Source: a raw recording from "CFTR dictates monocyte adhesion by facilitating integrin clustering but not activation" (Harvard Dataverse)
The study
The authors ask how CFTR, the channel mutated in cystic fibrosis, affects monocyte adhesion and the integrins involved. Flow-chamber recordings were made on three days, with or without the chemokine CCL2 and with 0, 10 or 50 µM CFTR inhibitor.

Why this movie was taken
It is one field of the condition with CCL2 and no inhibitor, to be compared with the other conditions. The monocytes' source is not recorded for this assay. The run label is '5P10I10CCL2'; the paper describes a chamber coated with P-selectin and ICAM-1. One panel, greyscale transmitted light with DIC-like relief; nothing is fluorescently labelled, so integrins cannot be seen. Dark bands at top or bottom appear to be channel walls. Flow is inferred to run right to left; shear stress and time since flow began are unknown. No addition during the movie is recorded. 512 x 512 px, about 0.97 µm per pixel (inferred). 200 frames, 0.3 s apart, 0 to 59.7 s: every third raw frame, fixed contrast, no registration or shading correction. No printed clock. 'Rolling' names the assay, not each cell's behaviour. Cell density differs between fields. The file was not chosen for what it shows and may be uneventful.

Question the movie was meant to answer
How do monocytes under flow move or stay in place on this surface over about one minute with CCL2 and no CFTR inhibitor?

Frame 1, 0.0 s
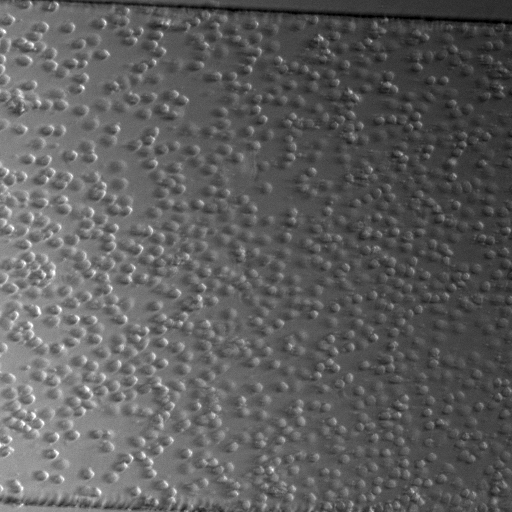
Monocytes crowd the floor of a flow chamber that stands in for an inflamed vessel wall, reduced to two adhesion ligands and a chemokine. P-selectin on the surface should bind PSGL-1 on the monocytes through fast, short-lived bonds that let flow roll a cell along. ICAM-1 is the ligand for the β2 integrins LFA-1 and Mac-1, which in resting leukocytes are mostly bent and bind weakly. In other work, CCL2 acting through CCR2 triggers inside-out signalling that extends these integrins, so a rolling cell can arrest. Because CFTR is not inhibited here, this field gives the reference behaviour: how many cells hold, roll or detach against the drag.

At this moment, roughly 800 monocytes lie between the channel walls, mostly round and about 10 µm across, singly or in short strings and clumps. Few look elongated, so there is little sign of spreading, though a firmly arrested cell can still be round. Sharp cells sit beside blurred ones of lower relief, so the cells lie at more than one height: the blurred ones may be pressed closer to the floor, or lie above the focal plane, and motion during exposure could also blur them. Clumping may reflect cell-cell capture or simply dense loading. One frame cannot separate bound cells from merely settled ones; displacement along the flow axis will.

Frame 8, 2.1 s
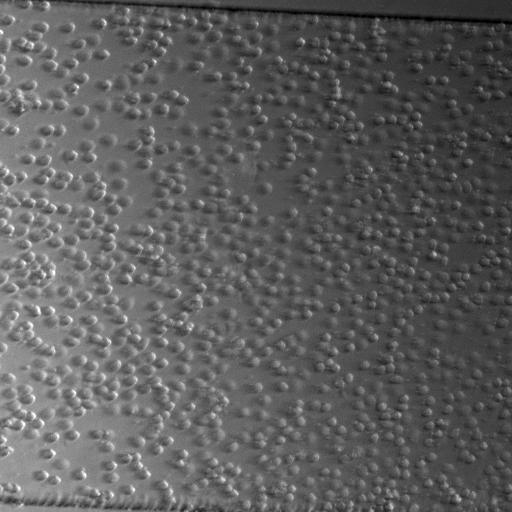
The monocytes already show three behaviours: most hold their place against the flow, a minority creep downstream, and a few loose groups travel much faster. Over 2.1 s, about nine in ten keep the same position and neighbours. Roughly 80 cells shift more than 3 µm, all toward the downstream end, typically 6 to 10 µm, or 3 to 5 µm/s. Movement this slow and in a common direction fits rolling, probably on short-lived P-selectin–PSGL-1 bonds, perhaps with some drag from β2 integrin–ICAM-1 bonds. Rotation is not resolved, however, and without the shear rate, unbound cells tumbling slowly along the floor remain possible. The stationary cells are consistent with integrin arrest, but 2 s cannot separate that from a long pause.

Near the lower wall, one loose group covers almost 40 µm in the first 0.9 s and then slows among stationary cells, while another farther upstream covers about 50 µm in 2.1 s. Such groups probably stand higher in the flow and have few surface bonds.

Most blurred cells stay put, and the movers are mostly sharp, so the blurred ones may sit closer to the floor. Some apparent clumps change as a moving cell overlaps a stationary one, so not all are stable cell–cell contacts.

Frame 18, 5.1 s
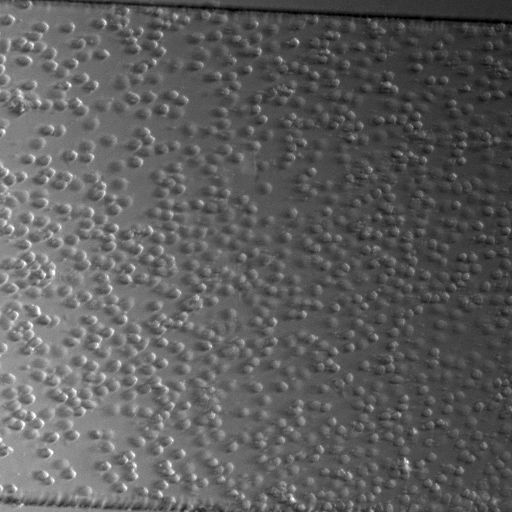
The monocytes still divide into holders and movers, and the single movers keep a slow pace. A lone cell near the lower wall shifts about 10 µm downstream in 3 s, roughly 3.5 µm/s, and others cover 7 to 15 µm. That this creep continues at a similar rate favours a repeating cycle of bonds forming ahead and breaking behind, as in selectin rolling, though rotation remains unresolved. Neighbours on the same surface stay put under presumably similar flow, so the difference probably lies in bond number or integrin state rather than local drag.

Small groups travel faster and can be braked abruptly. In the upstream half near the lower wall, a bright cluster absent at 2.1 s sweeps in smeared by its own speed, covers roughly 50 µm between 3.3 and 3.9 s, then only about 13 µm in the last 0.9 s as it reaches stationary cells. Such a group probably protrudes higher into faster flow, so more drag pulls on relatively few surface bonds; new contacts with the floor or with holders, or simple crowding, may slow it. Most stationary cells have now held for about 5 s, which strengthens but does not prove integrin-mediated arrest.

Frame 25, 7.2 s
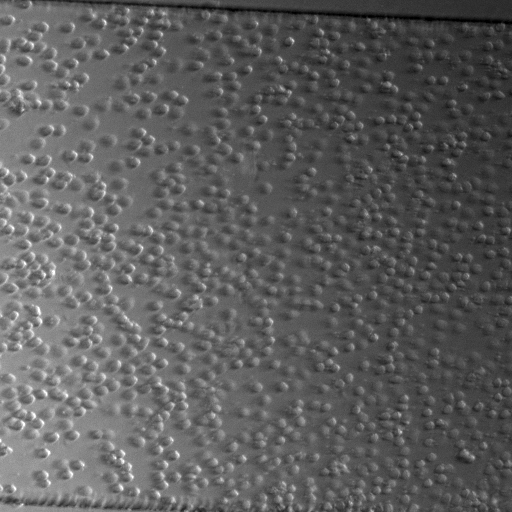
The monocytes keep dividing into holders and creepers, and close neighbours still differ cell by cell. In a small group of three in the downstream third, two members edge roughly 4 to 6 µm downstream while the third stays put. Neighbours this close should feel similar flow, so the difference probably lies in each cell's own bonds: more engaged integrin on the holder, mainly selectin bonds that keep turning over on the others. Place matters too: close to the lower wall about one cell in six shifts or leaves within 2 s, more than twice the share elsewhere, because most passing groups run there. The lone cell near the lower wall advances only about 3 µm, near 1.3 µm/s, as it passes a stationary neighbour, so creep is not uniform.

Most holders, including isolated cells and large clumps, have now resisted drag for over 7 s without obvious spreading. That fits stable adhesion, but integrin cannot be identified as the anchor.

The bright cluster near the lower wall has travelled on about 60 µm downstream, near 30 µm/s and in uneven steps, over holders that stay behind. Another has entered farther upstream, so weakly held groups continue to pass through.

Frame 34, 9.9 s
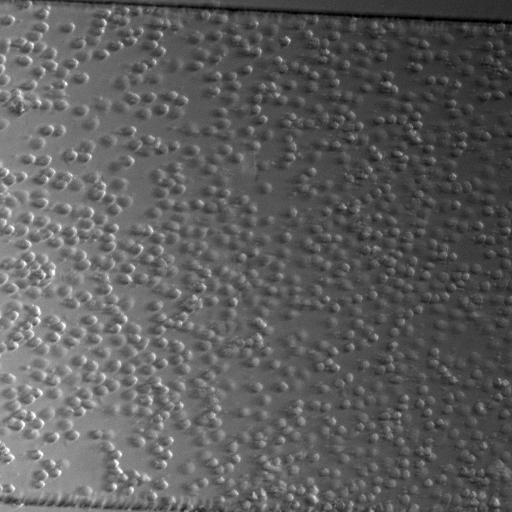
The monocytes are now reshuffling their groups: loosely held members slip downstream while anchored ones stay. In the downstream third, below the middle of the channel, a knot of cells opens up. Two members appear to travel roughly 25 µm in 2.7 s, close to 10 µm/s, while two others hold. A nearby string folds as its upstream end swings about 14 µm downstream past a slower end. Cell–cell contacts here therefore seem weaker or shorter-lived than the holders' attachment to the surface, so sitting in a clump does not by itself anchor a monocyte.

The lone cell near the lower wall advances about 8 µm, back near 3 µm/s, so its earlier slowing was a partial pause. Such uneven pace fits rolling on few, randomly breaking selectin bonds, although bumpy flow around neighbours could contribute.

Many isolated holders have now resisted drag for nearly 10 s, still round, consistent with integrin-supported arrest without visible spreading.

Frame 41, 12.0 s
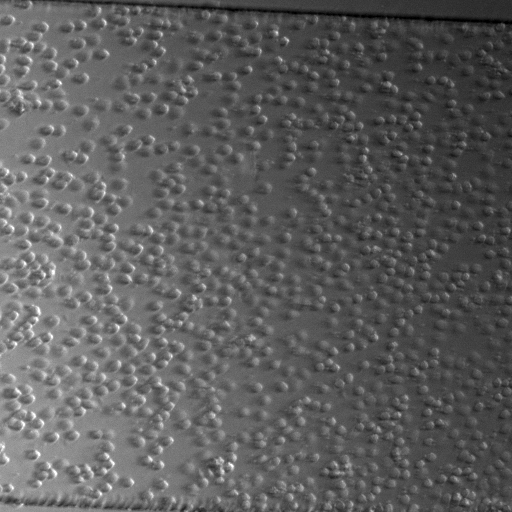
The monocytes now show a wider range of speeds: fixed holders, slow creepers, and clusters that travel much faster between pauses. Near the lower wall, a bright cluster well upstream advances by tens of micrometres within about a second. Farther downstream, the cluster followed since about 5 s, or a group that has exchanged members with it, halts beside stationary cells from about 10.5 to 11.4 s, loosens, then moves on and tightens again by 12.0 s, roughly 25 µm farther on. From 5.1 to 12.0 s it averages about 25 to 30 µm/s, far above the 1 to 5 µm/s creep, so flow probably carries such groups between brief contacts with the surface or other cells. That supports drag on a taller aggregate outrunning its few bonds, though cluster composition is unknown.

Also near that wall, a string of cells drifts about 10 µm downstream and rearranges so that several members now lie on its downstream side, as if flow is pivoting them around slower cells.

Isolated holders and the large downstream clumps have kept their places for 12 s, even with groups passing nearby. This strengthens the case for stable adhesion, but β2 integrin remains an inferred anchor.

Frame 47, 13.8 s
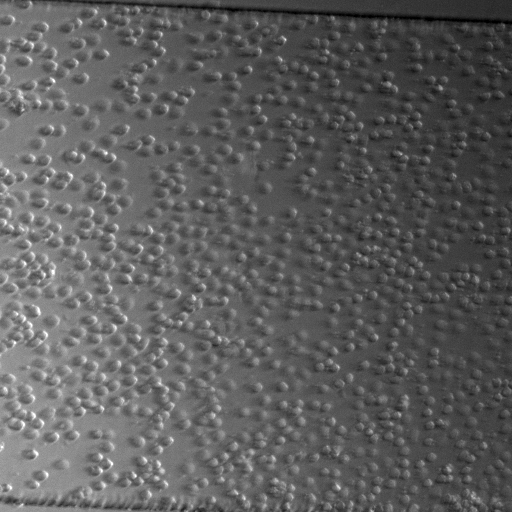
Small aggregates of monocytes now carry most of the movement, while the individually anchored cells beneath and beside them hold. Near the lower wall, the bright cluster followed earlier advances about 65 µm downstream in 1.8 s, and another appears to cover about 90 µm, so they average roughly 35 to 50 µm/s. Their steps are uneven, which suggests brief catches on the surface or on other cells. At the downstream end of that wall, a loose group slides into a slow-moving knot of cells at about 12.6 s, is drawn out into a row within 0.3 s and is gone by 13.2 s, apparently taking part of the knot along, while isolated holders on either side stay.

Near the upper wall, another group appears to shift about 50 µm and leaves several round cells behind, close to their old positions. The holders evidently withstand such passages, and some of that clump was temporary overlap.

In mid-channel, a compact cluster creeps about 10 µm, then opens into a low row of cells. Its members have probably slid apart as some gripped the surface, so cell–cell contacts yield before the anchored cells do. Many isolated holders remain fixed and round at nearly 14 s, consistent with integrin-supported arrest but not proof of it.

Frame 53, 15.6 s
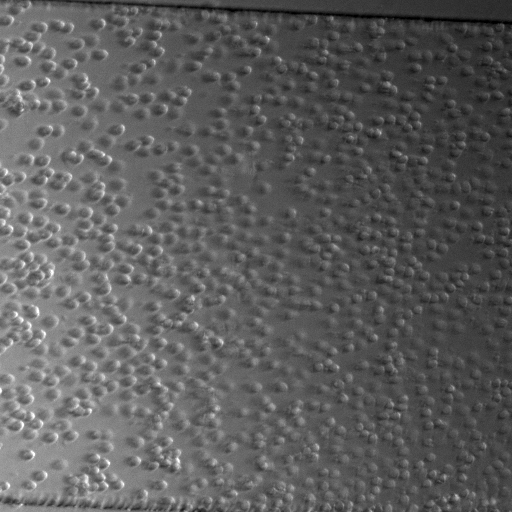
Monocyte aggregates keep passing along the chamber in an uneven stop-and-go way while anchored cells hold. Near the lower wall, two compact clusters each travel roughly 60 µm downstream in 1.8 s, averaging about 35 µm/s. The leading one reaches a few stationary cells early on, then slows almost to a stop beside them. This fits holders catching passing cells, though contact cannot be told from overlap. The trailing one nearly stalls from about 14.4 to 15.0 s, then jumps some 30 µm in the last 0.3 s. Both slow at about the same time, but slow creepers elsewhere go on at roughly 1 to 2 µm/s throughout, so the flow has not stopped and each cluster is probably held locally.

The trailing cluster stays compact, so its cell–cell contacts probably outlast its surface bonds, unlike the looser groups that came apart. Near the downstream end, the lone cell advances only about 3 µm while a close neighbour stays fixed. The large downstream clumps also hold, still consistent with, but not proof of, integrin-supported arrest.

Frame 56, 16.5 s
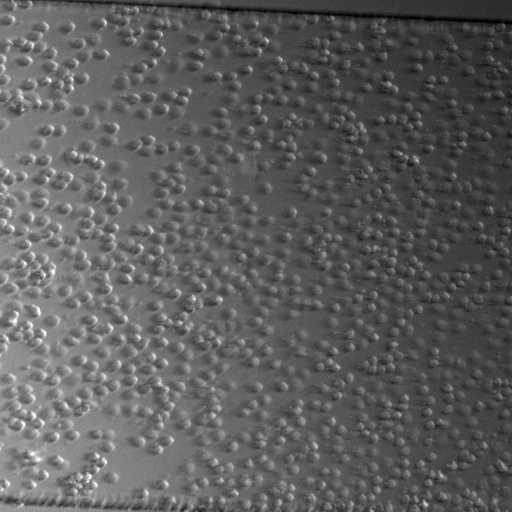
One monocyte aggregate now tears free from where it had stalled, so catching by holders is often brief, while another stays caught. Near the lower wall, the trailing cluster barely moves at first, shifts about 25 µm by 16.2 s, already smeared by its speed, and by 16.5 s lies some 90 µm farther on. That is close to 300 µm/s, probably near the speed of cells carried freely, as if its last load-bearing bonds had gone. It overtakes the leading cluster, which keeps its place and shape beside its holders. Two creeping cells in the runaway cluster's path are gone afterwards, while cells just beside the path stay, so weakly held neighbours can be swept off with it.

Near the upper wall, a small group does the reverse: it moves roughly 12 µm in the first 0.3 s, then slows to a few micrometres per step beside stationary cells. One group speeding up while another slows argues for local bonding or crowding rather than a shared change in flow.

Most holders keep their neighbours; their slight common upstream shift is image movement.

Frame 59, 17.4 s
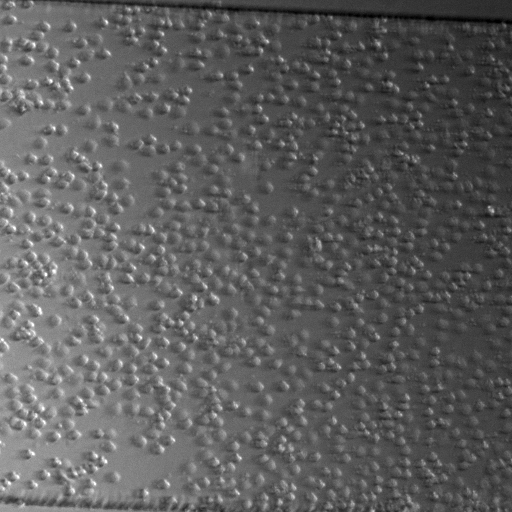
Anchored monocytes are still holding while flow strips or rearranges weakly attached groups, and one aggregate comes apart where it had stalled. Near the lower wall, the overtaking cluster, now at the downstream edge, advances only roughly 10 µm by 16.8 s and is gone by 17.1 s, leaving round cells behind. It most likely left the field after one more brief retention.

The leading cluster, stalled just upstream, does the opposite: by 17.4 s it has loosened into a low, uneven row beside stationary neighbours. Some members have probably gripped the surface while others slid past. Of these two groups, the one that stayed compact was carried away, and the one that stayed came down into a row, as expected if surface bonds and cell–cell contacts compete for the load. Farther upstream, another group appears to travel about 25 µm in 0.9 s, close to 30 µm/s.

Most holders keep their neighbours after more than 17 s. Their sharper, smaller-looking outlines change together, suggesting a focus shift rather than contraction or integrin-driven spreading.

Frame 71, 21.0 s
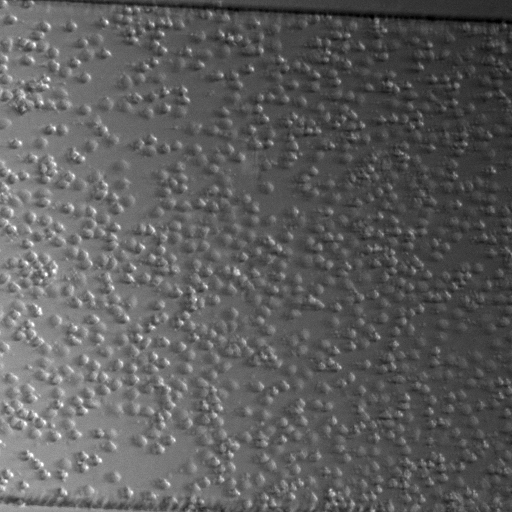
Passing monocyte aggregates are being braked locally, dropping from flow-carried speed to a creep, while holders survive being overrun. Near the lower wall, a compact cluster travels about 40 µm by 18.6 s, roughly 35 µm/s, then only about 12 µm in the next 2.4 s as it meets other cells. A second cluster, nearer mid-channel, slows over a stationary group around 18.6 to 19.2 s, jumps about 45 µm by 19.8 s, then creeps at roughly 10 µm/s. The first barely moves during that jump, which argues further against shared flow or frame timing as the main cause. Members have probably formed new bonds to the surface or to neighbours, though crowding could also slow them, and which molecules act is not visible.

The overrun group keeps its arrangement once the cluster leaves, so its attachment outlasts these collisions. Most isolated holders and the large downstream clump remain at 21 s, still round, consistent with integrin-supported arrest.

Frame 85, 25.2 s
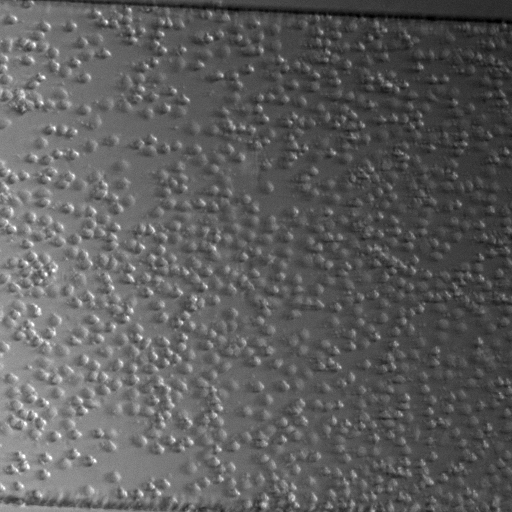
Monocyte groups are both gaining and losing members, and anchored cells act as catching sites that can hold arrivals for seconds. In the downstream half below mid-channel, a few creeping cells shift roughly 15 to 20 µm by 23.1 s, come up against a stationary string, and stay beside it with little movement for about 2 s. This is a longer retention than the brief catches nearer the lower wall, probably through new surface bonds or contact with the holders, though crowding could also stop them.

Near the lower wall at the downstream end, a small cluster unravels into a row. Its leading cell seems to average about 5 µm/s and its trailing one about 2 µm/s, which suggests that bond turnover differs from cell to cell. Elsewhere, a loose ring of cells appears beside holders only in the last 0.6 s, probably carried from upstream, while some downstream knots have thinned.

The large downstream clump and many isolated, still round cells hold beyond 25 s, again consistent with integrin-supported arrest.

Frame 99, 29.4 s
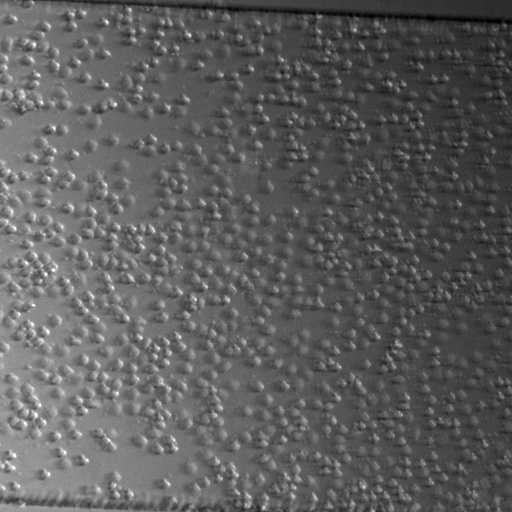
Monocytes are extending a relay of capture and release, in which holders detain an arriving group while a loose member travels on to be caught again downstream. In the downstream third near the lower wall, a compact cluster arrives by 25.8 s and opens into a low rosette that stays beside stationary cells through 29.4 s. This retention of more than 3 s outlasts most earlier catches, perhaps because cells that were stacked now reach the floor and form their own bonds, though crowding could also detain them. A round cell appears just downstream by 27.9 s, probably shed from the rosette, and by 29.4 s it seems to be lodged between two holders.

Closer to the lower wall, two neighbouring cells creep roughly 13 and 7 µm, about 3 and 1.7 µm/s, while another nearby stays put. Slow, rolling-like motion therefore persists alongside arrest, again varying cell by cell. The large downstream clump and many round, isolated holders remain after 29 s, still consistent with integrin-supported arrest.

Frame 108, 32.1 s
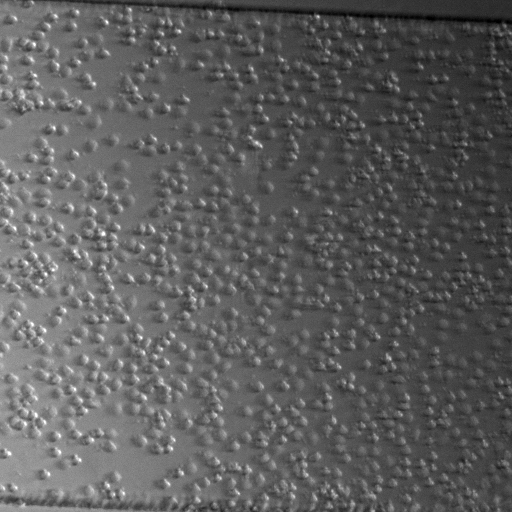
Arriving monocyte groups keep being braked where they meet anchored cells, and strings partly held at the surface are pulled out by the flow. In the downstream third, near mid-channel, a group covers roughly 20 µm by 30.0 s, slows to below 10 µm/s, pauses from 31.2 to 31.8 s among stationary cells, then slips on about 10 µm. Braking in steps would fit new bonds accumulating to the surface or to holders, though crowding could do the same, and the late slip shows that the hold was not yet secure.

Near the lower wall, a short slanted string holds its shape until about 30.6 s, then swings open: its upstream end stays put while the rest moves some 15 to 20 µm downstream to a stationary cell. One gripping member can apparently tether the others, so cell–cell contacts sometimes bear load. The nearby rosette has now stayed for over 6 s, a sturdier capture than most.

The two creepers now both move at about 2 µm/s beside an unmoved neighbour. The large clumps and many round holders persist past 32 s without visible spreading.

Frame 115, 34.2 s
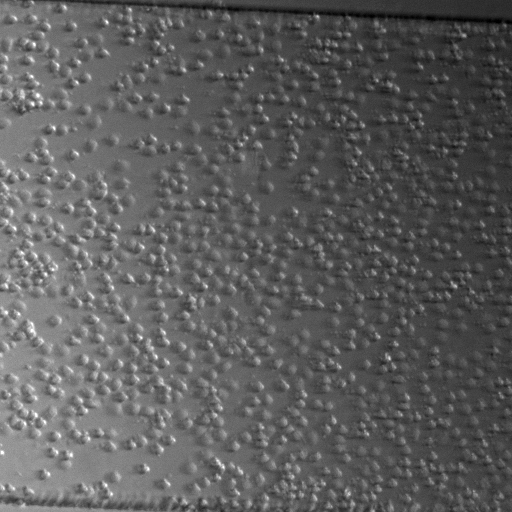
Monocyte groups are showing that a recent capture can fail suddenly, although the long-standing holders hardly ever let go. At the downstream end below mid-channel, a compact rosette keeps its shape until 33.9 s, then within 0.3 s folds into a narrower stack, apparently with fewer members. This abruptness would fit a few load-bearing bonds giving way and the load shifting to the rest. Just upstream, one of two adjacent cells, which had crept in only shortly before, leaves between 33.6 and 33.9 s while its partner stays. Its arrival against the rosette could also have triggered the collapse. Of more than 700 cells in place for at least 10 s beforehand, only about one is lost in this interval, so release falls mainly on cells that have not settled.

Near the lower wall, a small doublet moves about 9 µm, close to 4 µm/s, while a neighbour barely shifts; a knot farther upstream opens into a row. Near the upper wall, a short string moves downstream onto the large clump, which now looks fuller, so it probably captured those cells.

Many round holders remain past 34 s, consistent with integrin-supported arrest.

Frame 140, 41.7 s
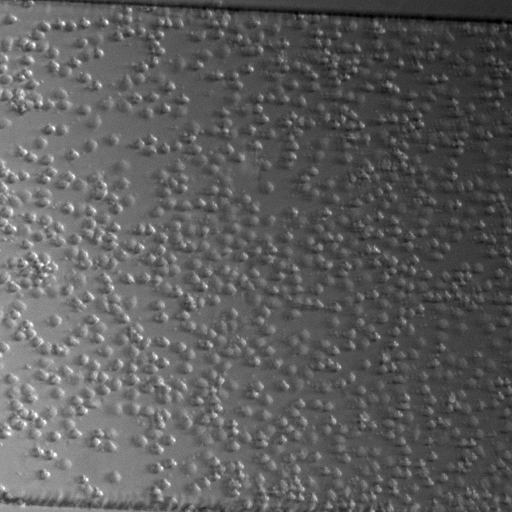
Monocytes keep exchanging places between catching sites, while the sites themselves persist. In the downstream third, below mid-channel, a rosette opens and tightens over the same spot. A small group appears to leave it around 37.8 s, travel roughly 65 µm at about 15 to 20 µm/s, and end beside a string of holders at 41.7 s. Both the donor and the receiving string keep members, so the sites outlast the cells passing through them.

Near the lower wall, a doublet creeps about 15 µm in 7.5 s, near 2 µm/s and slower than the 4 µm/s seen before. A lone round cell close by does not move, so slow rolling-like travel and firm hold still coexist under nearly the same flow, probably reflecting different bond numbers or integrin states. Just upstream, a loose row gives way to a compact rosette, so cells gather as well as unravel.

Near the upper wall at the downstream end, new cells fill gaps between holders, perhaps shed by a passing group. Many isolated holders remain round at nearly 42 s, still consistent with integrin-supported arrest.

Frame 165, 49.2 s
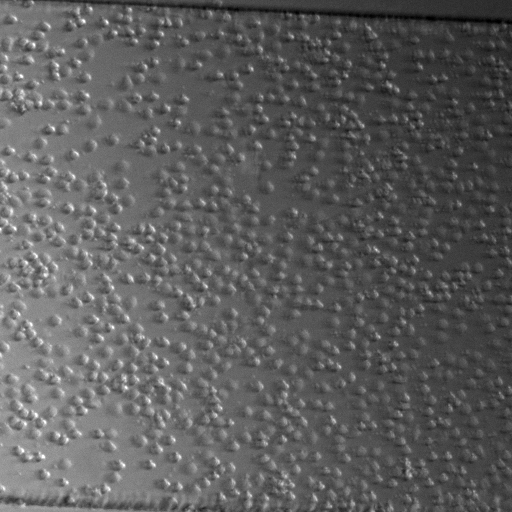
Monocyte aggregates can also cross a crowded layer of holders, caught briefly and released several times on the way. In the downstream third, below mid-channel, a cluster that had been creeping is approached by a second group, moves off at about 46 s onto a dense patch, pauses there for about 1 s, runs on at roughly 30 µm/s from 47.4 to 48.6 s, then slows again by 49.2 s. Altogether it covers roughly 65 to 70 µm, near 20 µm/s on average. The cells beneath mostly keep their places, so the cluster is probably riding over them. Stop-and-go would fit fleeting cell-cell bonds; in other work, L-selectin on one leukocyte binds PSGL-1 on another. Simple bumping over cells could do it too.

Nearer the downstream end, a string loses two or so upstream members while its downstream rosette stays, so anchorage differs even within one string. Near the lower wall, the doublet pulls apart past the same unmoved lone cell: its leading member creeps about 19 µm and its trailing one about 8 µm, and a third cell joins them.

Traffic is thinning: about 6% of cells now shift or leave within 2 s, against 8 to 10% before 38 s. The large downstream clump rearranges in place, and many round holders persist beyond 49 s without visible spreading.

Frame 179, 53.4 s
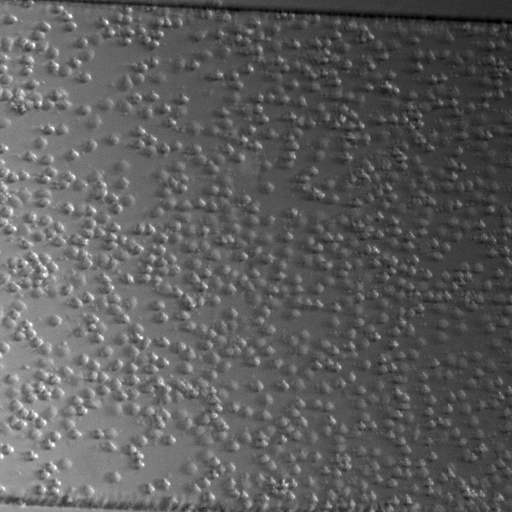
Fast-moving monocyte aggregates are still stopped only at certain places, and one that crossed a crowded patch is now slowing. In the downstream third, below mid-channel, the compact cluster followed earlier appears to advance about 70 µm in 4.2 s, near 17 µm/s, but unevenly: it pauses around 51 s, loosens, moves on, then slows beside two stationary cells. Fleeting contacts with the cells beneath, or simple bumping, could produce this stop-and-go.

Farther upstream, another group reaches a slanted string by 50.7 s, barely moves until about 51.9 s, then is drawn out into a row roughly 30 µm long. Some members probably stay gripped while flow pulls the others.

Near the lower wall, a small stack advances roughly 20 µm, most of it within little more than a second, and a former doublet member creeps at about 2 µm/s. The cells that change place here are mainly such creepers: of some 750 cells across the field that had already held for 10 s or more, only about three are lost in this interval. The large downstream clump and many round holders remain, consistent with integrin-supported arrest.

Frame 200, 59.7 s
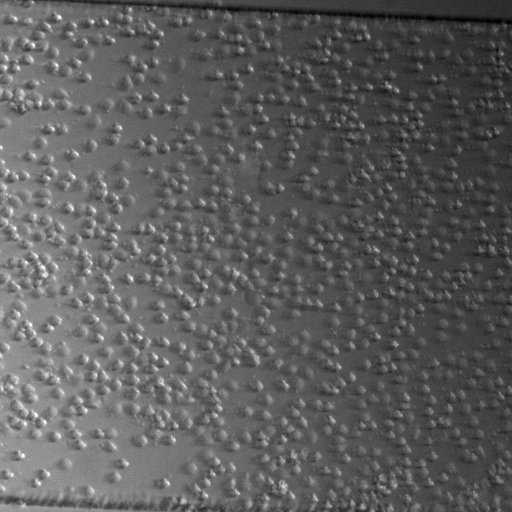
Monocytes end the minute with the same division but less traffic: most hold, some creep, and aggregates travel until anchored cells brake them. About 5% of cells now shift or leave within 2 s, roughly half the early share, so either fewer loose cells arrive or more of them have settled. Between mid-channel and the lower wall, a compact cluster appears to cover about 95 µm from 55.5 to 58.8 s, nearly 30 µm/s, then almost stops beside cells at the downstream end. A small stack nearer the lower wall shows relay capture: it advances about 20 µm onto a holder by 54.6 s, pauses about 2 s, then one member seems to pass on and lodge beside the next holder by 57.6 s. New surface or cell–cell bonds probably brake these arrivals, though crowding could too. A nearby single cell creeps roughly 13 µm, about 2 µm/s, as in rolling.

The large downstream clump and many round holders persist to 59.7 s. Their stability fits chemokine-supported integrin arrest, but without spreading or labelled integrins the anchor remains unidentified. This field supplies the uninhibited reference; only comparison across conditions can reveal CFTR's contribution.

